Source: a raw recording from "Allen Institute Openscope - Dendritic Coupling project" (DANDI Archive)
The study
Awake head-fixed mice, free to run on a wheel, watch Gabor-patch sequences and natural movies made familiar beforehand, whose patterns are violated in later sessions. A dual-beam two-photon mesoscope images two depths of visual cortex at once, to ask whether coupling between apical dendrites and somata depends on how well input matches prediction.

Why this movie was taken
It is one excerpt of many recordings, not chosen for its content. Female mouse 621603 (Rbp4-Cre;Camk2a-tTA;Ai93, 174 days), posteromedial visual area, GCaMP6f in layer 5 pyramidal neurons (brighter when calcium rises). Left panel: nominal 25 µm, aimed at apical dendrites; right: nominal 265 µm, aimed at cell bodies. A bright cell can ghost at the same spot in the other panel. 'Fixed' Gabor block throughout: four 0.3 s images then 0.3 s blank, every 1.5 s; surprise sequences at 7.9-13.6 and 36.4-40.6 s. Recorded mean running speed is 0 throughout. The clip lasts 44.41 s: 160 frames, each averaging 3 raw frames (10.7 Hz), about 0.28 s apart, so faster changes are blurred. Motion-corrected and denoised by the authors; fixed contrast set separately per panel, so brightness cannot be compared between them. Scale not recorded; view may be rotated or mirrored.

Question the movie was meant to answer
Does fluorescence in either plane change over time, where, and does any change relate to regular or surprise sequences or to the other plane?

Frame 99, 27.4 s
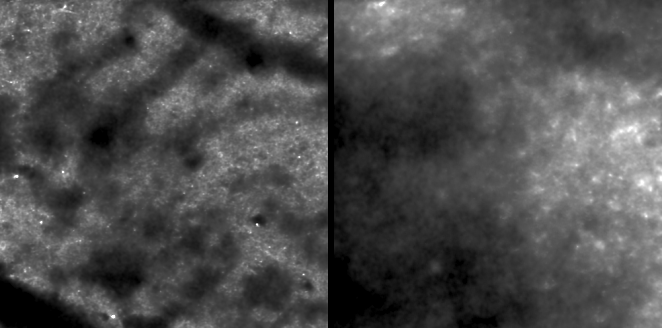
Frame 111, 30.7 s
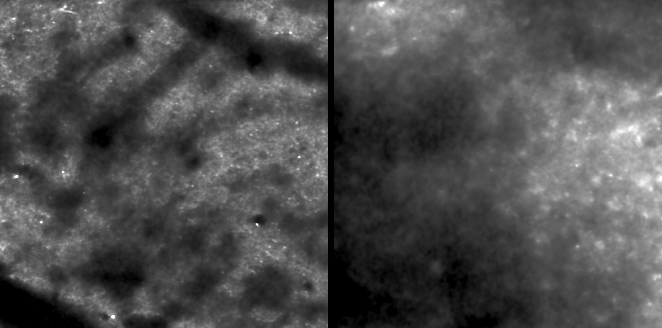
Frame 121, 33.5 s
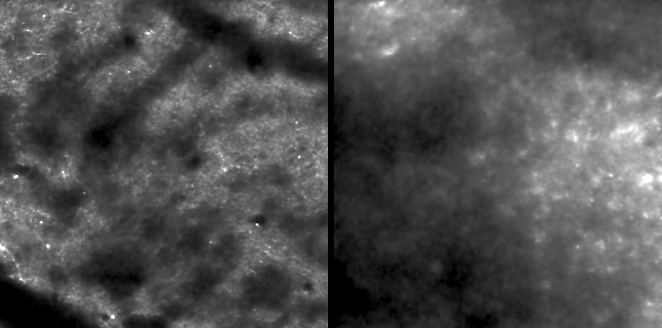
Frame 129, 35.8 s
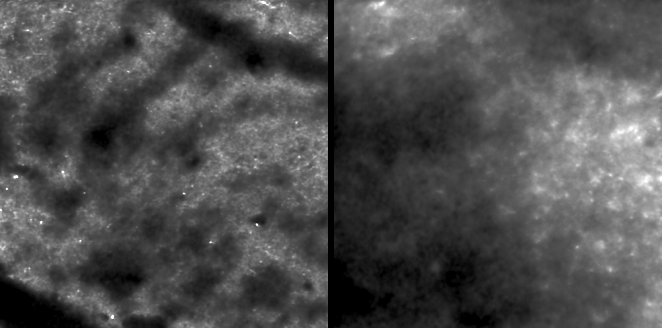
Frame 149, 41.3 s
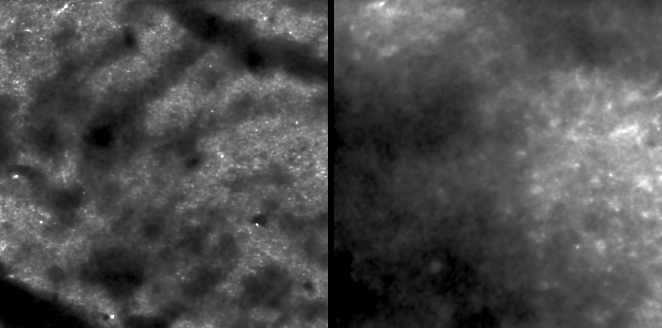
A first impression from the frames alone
Candidate single-neuron event spanning deep compartment and tuft, during familiar sequences. Seen: the deep profile is strongly bright at 33.8-34.1 s, several tuft segments rise and fall with it, and both are near baseline by about 34.9 s. The tuft segments surround the profile and differ from it in shape, so a ghost explains them poorly. Established: back-propagating bursts and dendritic calcium spikes can fill trunk and tuft together. Inference: this is one layer 5 neuron. The event falls more than 2 s before the second surprise block, so strong cross-depth activity needs no violation. Other far-apart sites were also active near 33.5 s, so separate co-active cells remain possible.

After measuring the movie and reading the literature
Deep and surface parts brighten together once
Once in 44 seconds, a structure deep in the mouse visual cortex and several thin branches near the surface above it brightened together for about half a second, probably but not provably because they belong to one nerve cell.

Layer 5 pyramidal cells carry an apical dendrite to the brain surface, where it branches into a tuft. Bursts can invade the tuft and tuft calcium spikes can drive bursts, so tuft, trunk and soma often light up together. Francioni and colleagues showed this in V1 with reconstructed cells (PMC6974354).

The first reader's observation is real, once in 44 s. At frames 122-123 (33.8-34.1 s) an elongated deep profile rose by at least 97 raw units, 24 robust SD. All five nearest tuft segments peaked at frame 122 (z 23-34), with the same fraction of peak one frame earlier as the profile (0.25-0.29 against 0.29). By frame 126 all were at 0.07-0.20 of peak.

That these are one neuron is likely but not shown. The deciding test, tracing the branches to a trunk, cannot be run, and one event cannot show repeated co-firing. Evidence against comes from the same mouse. With each plane registered separately, the same deep location fired strongly twice 13 days earlier and weakly one day earlier, and the mapped segments followed in none of these. In the earliest session one strong deep event had no active tuft pixel nearby. Different focus or attenuation could explain that; so could a different cell. Other sites were active in the same second, including a lower-left tuft cluster that mostly rose earlier (four of five segments) and three farther segments with similar timing.

Across six movies, 31 of 123 deep events had significant nearby tuft activity, against 3.8 by time shift and 8.4 by same-frame site swap, and the excess survives other radii and thresholds. But 43 of 123 had no active tuft pixel nearby, and one movie showed no excess. Coupling of nearby structures across depth is therefore common here, not universal.

Could processing have made it? Shapes differ between planes and lateral motion was steady, so ghosting and motion do not explain it; weak bleed near the Y-shaped branch is likely. Averaging to 0.28 s and denoising hide the order of activation and make time courses look more alike. Clipping makes the deep peak a lower bound. The 44 s excerpt limits the count to one.

The event came about 2.5 s before the surprise block, so this one did not need a violation. It says nothing about whether violations change coupling.

Verdict: event confirmed; one-neuron origin about 60%; mechanism and direction untested; phenomenon already known. New here are only the area, the nominal 240 um separation and the stimulus setting. No paper on this dandiset was found.

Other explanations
1. Neighbouring neurons co-active in a brief population event, about 30%. For: the lower-left cluster, three farther segments and a deep site at (316,178) were active within the same second; same-frame site swaps still give 8.4 of 123; the mapped segments did not follow the deep site in 2 of 2 other sessions. Against: the lower-left cluster mostly rises earlier (4 of 5 segments), and near activity exceeds the swap null. At 0.28 s per frame, matching time courses do not prove one cell.
2. Crosstalk between planes, about 5% as the whole cause; a partial contribution is likely. Against: 4 of 5 segments lie off the profile, and deep high-pass signal in the segments is -3 to +5 against 52-91 in the tuft. For a partial part: tuft pixels within the core, segments removed, rise about 20 units against 10 in a ring; the Y-shaped branch overlaps the deep glow, so it is the weakest evidence.
3. Motion, focus or processing artefact, about 5%. Lateral shifts were steady; a brief axial shift cannot be measured directly, but would not brighten selected branches only (inference). Denoising may have smoothed time courses.

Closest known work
Nearest: PMC6974354 (Francioni 2019; opened in passages). Same: tuft branches of one L5 neuron rise together (r=0.92, 14 neurons) and with trunk and soma; about 40% of somatic events fade towards the tuft; visual stimulation and locomotion do not change coupling. Differs: V1, sparse labelling with reconstruction, planes 170 um apart, no learned sequences. Left as new: only the area (PM), the larger nominal separation (240 um) and the familiar-sequence setting, none with proven cell identity.
PMC10860604 (opened in passages): Gabor violations in V1, soma and dendrite from different cells; cites strong soma-dendrite coupling elsewhere.
PMC11677229 and PMC7001879 (abstracts only): tuft-wide calcium spikes in barrel cortex.

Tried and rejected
Ghost as the whole cause: rejected; a weak contribution is not. Lateral motion: rejected.
Re-finding the cell: the first attempt used the tuft shift for both planes and misplaced the deep mask by about 7-13 px. Redone with separate deep registration (r 0.71-0.80): deep activity in 2 of 2 movies, mapped segments in 0 of 2. The day-161 tuft panel had little detectable activity (at most 37 px near the site), so absence there is weak evidence. A check failed on a software argument.
Population test: null in rec_15983984 (2 of 15; time-shift p=0.14, swap p=0.85). Radius and threshold varied; other settings were not.
Surprise dependence: not tested, 1 event cannot test it.

